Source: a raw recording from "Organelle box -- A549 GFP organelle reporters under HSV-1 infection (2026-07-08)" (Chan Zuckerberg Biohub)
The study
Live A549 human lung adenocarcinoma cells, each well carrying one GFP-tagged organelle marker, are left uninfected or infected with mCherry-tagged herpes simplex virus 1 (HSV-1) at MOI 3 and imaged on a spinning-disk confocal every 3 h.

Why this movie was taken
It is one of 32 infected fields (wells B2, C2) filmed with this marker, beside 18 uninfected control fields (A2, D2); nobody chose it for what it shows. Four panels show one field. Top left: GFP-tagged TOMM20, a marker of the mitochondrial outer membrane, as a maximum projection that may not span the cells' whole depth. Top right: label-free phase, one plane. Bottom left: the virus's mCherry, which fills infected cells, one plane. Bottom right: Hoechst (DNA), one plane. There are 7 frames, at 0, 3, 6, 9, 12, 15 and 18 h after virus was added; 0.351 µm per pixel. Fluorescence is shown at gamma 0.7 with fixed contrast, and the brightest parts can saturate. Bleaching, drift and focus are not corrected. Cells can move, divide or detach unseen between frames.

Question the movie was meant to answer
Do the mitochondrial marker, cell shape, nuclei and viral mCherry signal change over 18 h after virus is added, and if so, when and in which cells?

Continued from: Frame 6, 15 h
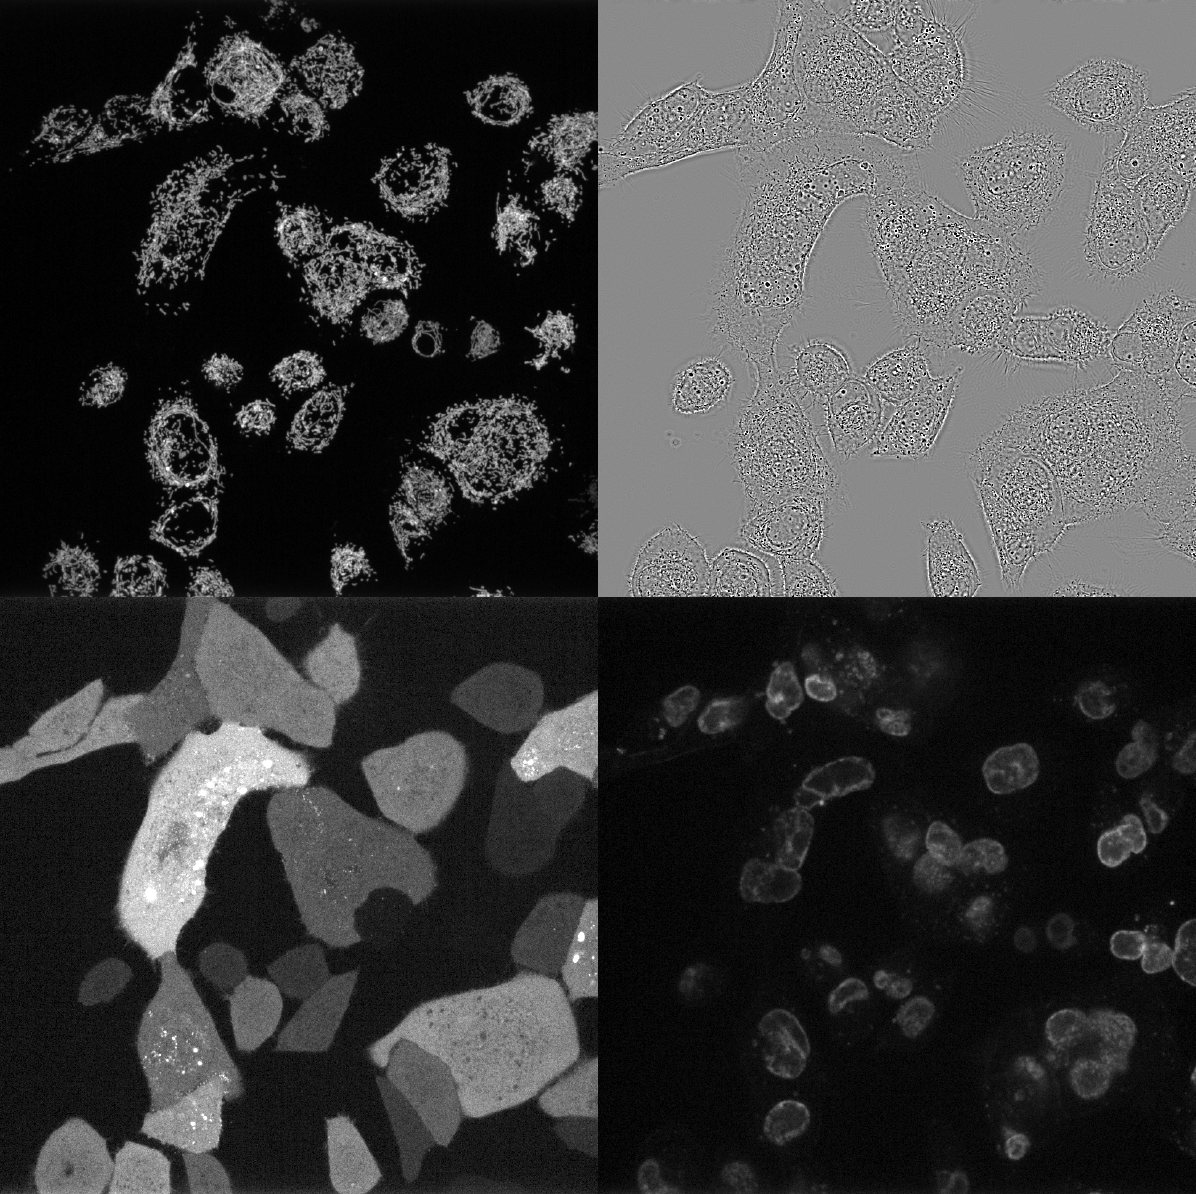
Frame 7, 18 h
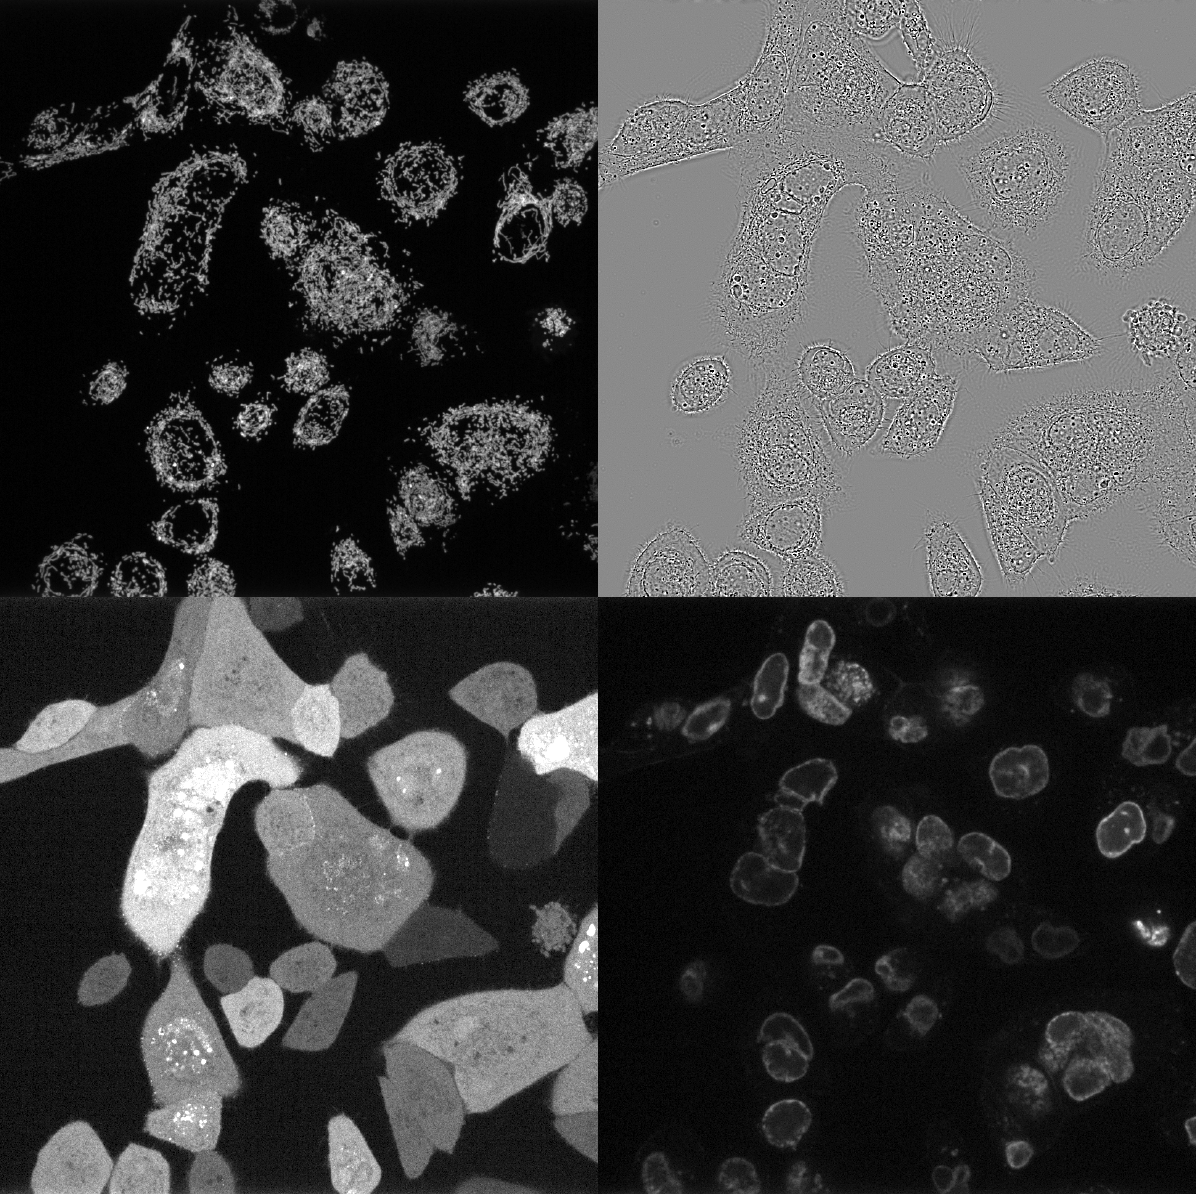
The infection is now producing cell death as well as probable fusion. One mCherry-positive cell at the right, spread at 15 h, has shrunk into a blebbed ball with compact, very bright Hoechst and collapsed mitochondria. That looks apoptotic, but the frames don't show the pathway.

The faint cell in the central syncytium's notch has probably been absorbed: the notch is gone, mCherry runs through evenly, and its nucleus and mitochondria have joined the central cluster. A punctate mCherry border still encloses one nucleus at that body's upper edge, so not every cell in the outline has merged. At the top, the small cell that matched its neighbour at 15 h is now clearly brighter, with sharp edges, so the two had not fused. The two small lagging neighbours form a positive, two-nucleus body.

mCherry still rises in most cells, and large aggregates crowd the upper-left syncytium, though the signal there is close to saturation; its short mitochondria now lie mostly around the nuclear area. A barely positive cell at the right instead has long threads around its nucleus, although that nucleus is already a hollow rim. Nuclear remodelling can therefore come before mitochondrial shortening, which probably goes with advanced infection or fusion.

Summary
HSV-1 must express its genes and copy its DNA inside each nucleus, and over 18 h this field went from no detectable viral expression to infection of almost every cell. mCherry was absent at 0 and 3 h, faint in about six cells at 6 h, strong in about ten bodies at 9 h and nearly everywhere by 15–18 h. The staggered onset probably reflects differences in virus dose and cell state, with some later spread possible. Nuclei in expressing cells changed from textured to hollow and rimmed, probably as replication compartments displaced chromatin. From 9 h cells retracted, opening the patch, and some rounded cells later partly re-spread. Multinucleated bodies with shared mCherry appeared, so some cells probably fused. Mitochondria first lengthened, at 6–9 h, and then became mostly short elements by 15–18 h, while TOMM20 signal fell. No dividing cell was seen, unlike in uninfected fields. One positive cell at the right became a blebbed, bright-Hoechst ball at 18 h, probably dying.

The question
Yes, all four features change, and four uninfected fields show which changes go with infection. Viral mCherry is clearest: it is first visible at 6 h, rises at different times in different cells through 18 h, and never appears in the controls. Nuclear hollowing is suggestive at 6 h, stronger at 9 h and widespread by 12–18 h; a second infected well shows it even more strongly. Overall Hoechst dimming is not viral, because control nuclei lose half or more of their signal too. Retraction is clear at 9 h, including in cells without detectable mCherry. Cell cover here fell from about 78% to 70%, whereas control cells divided and filled their fields. Mitochondrial rings at 3–6 h are equally common without virus. Lengthening is different: mean connected thread length rose from about 9 to 11–12 µm at 6–9 h here and similarly in the second infected well, but not in controls. This agrees with elongation reported during HSV-1 infection (PMC11045090, PMC9262197). Length then fell to about 7 µm by 18 h, no shorter than in crowded control cells, so the late change is a loss of the earlier elongation rather than clear excess fragmentation. At 12 h the faintest mCherry cells kept the longest threads. Total TOMM20 signal fell by about a third while it rose in controls, partly because the infected cells stopped multiplying and compacted.

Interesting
1. Fusion appears selective. Several nuclei share even mCherry from 9 h, yet touching cells keep sharp mCherry steps through 18 h. Even mCherry alone can mislead: two top neighbours matched at 15 h but differed again at 18 h. Fusion could need enough viral glycoprotein or a permissive partner. Confidence is moderate, since no merger was caught. Mixing cells carrying two cytoplasmic dyes, with membrane-labelled 3D imaging every few minutes, would test it.

2. Rounding can be reversible. Central cells rounded at 9 h, then became positive, and some re-spread by 15 h; the far-left cell did the same between 6 and 9 h. An early, temporary loss of adhesion or rise in contractility could explain this. Confidence is moderate because cell identity is inferred across 3 h gaps. Faster tracking with an adhesion marker, alongside controls, would test it.

3. mCherry puncta over nuclei in the upper-left syncytium at 9 h give way to large bodies from 12 h. They could be aggregated reporter, viral assemblies or lysosomes holding mCherry. The change is clear, but their identity is unknown, and near-saturated signal blurs them at 18 h. Staining for capsid and LAMP1, or blocking lysosomal acidification, would help separate these.

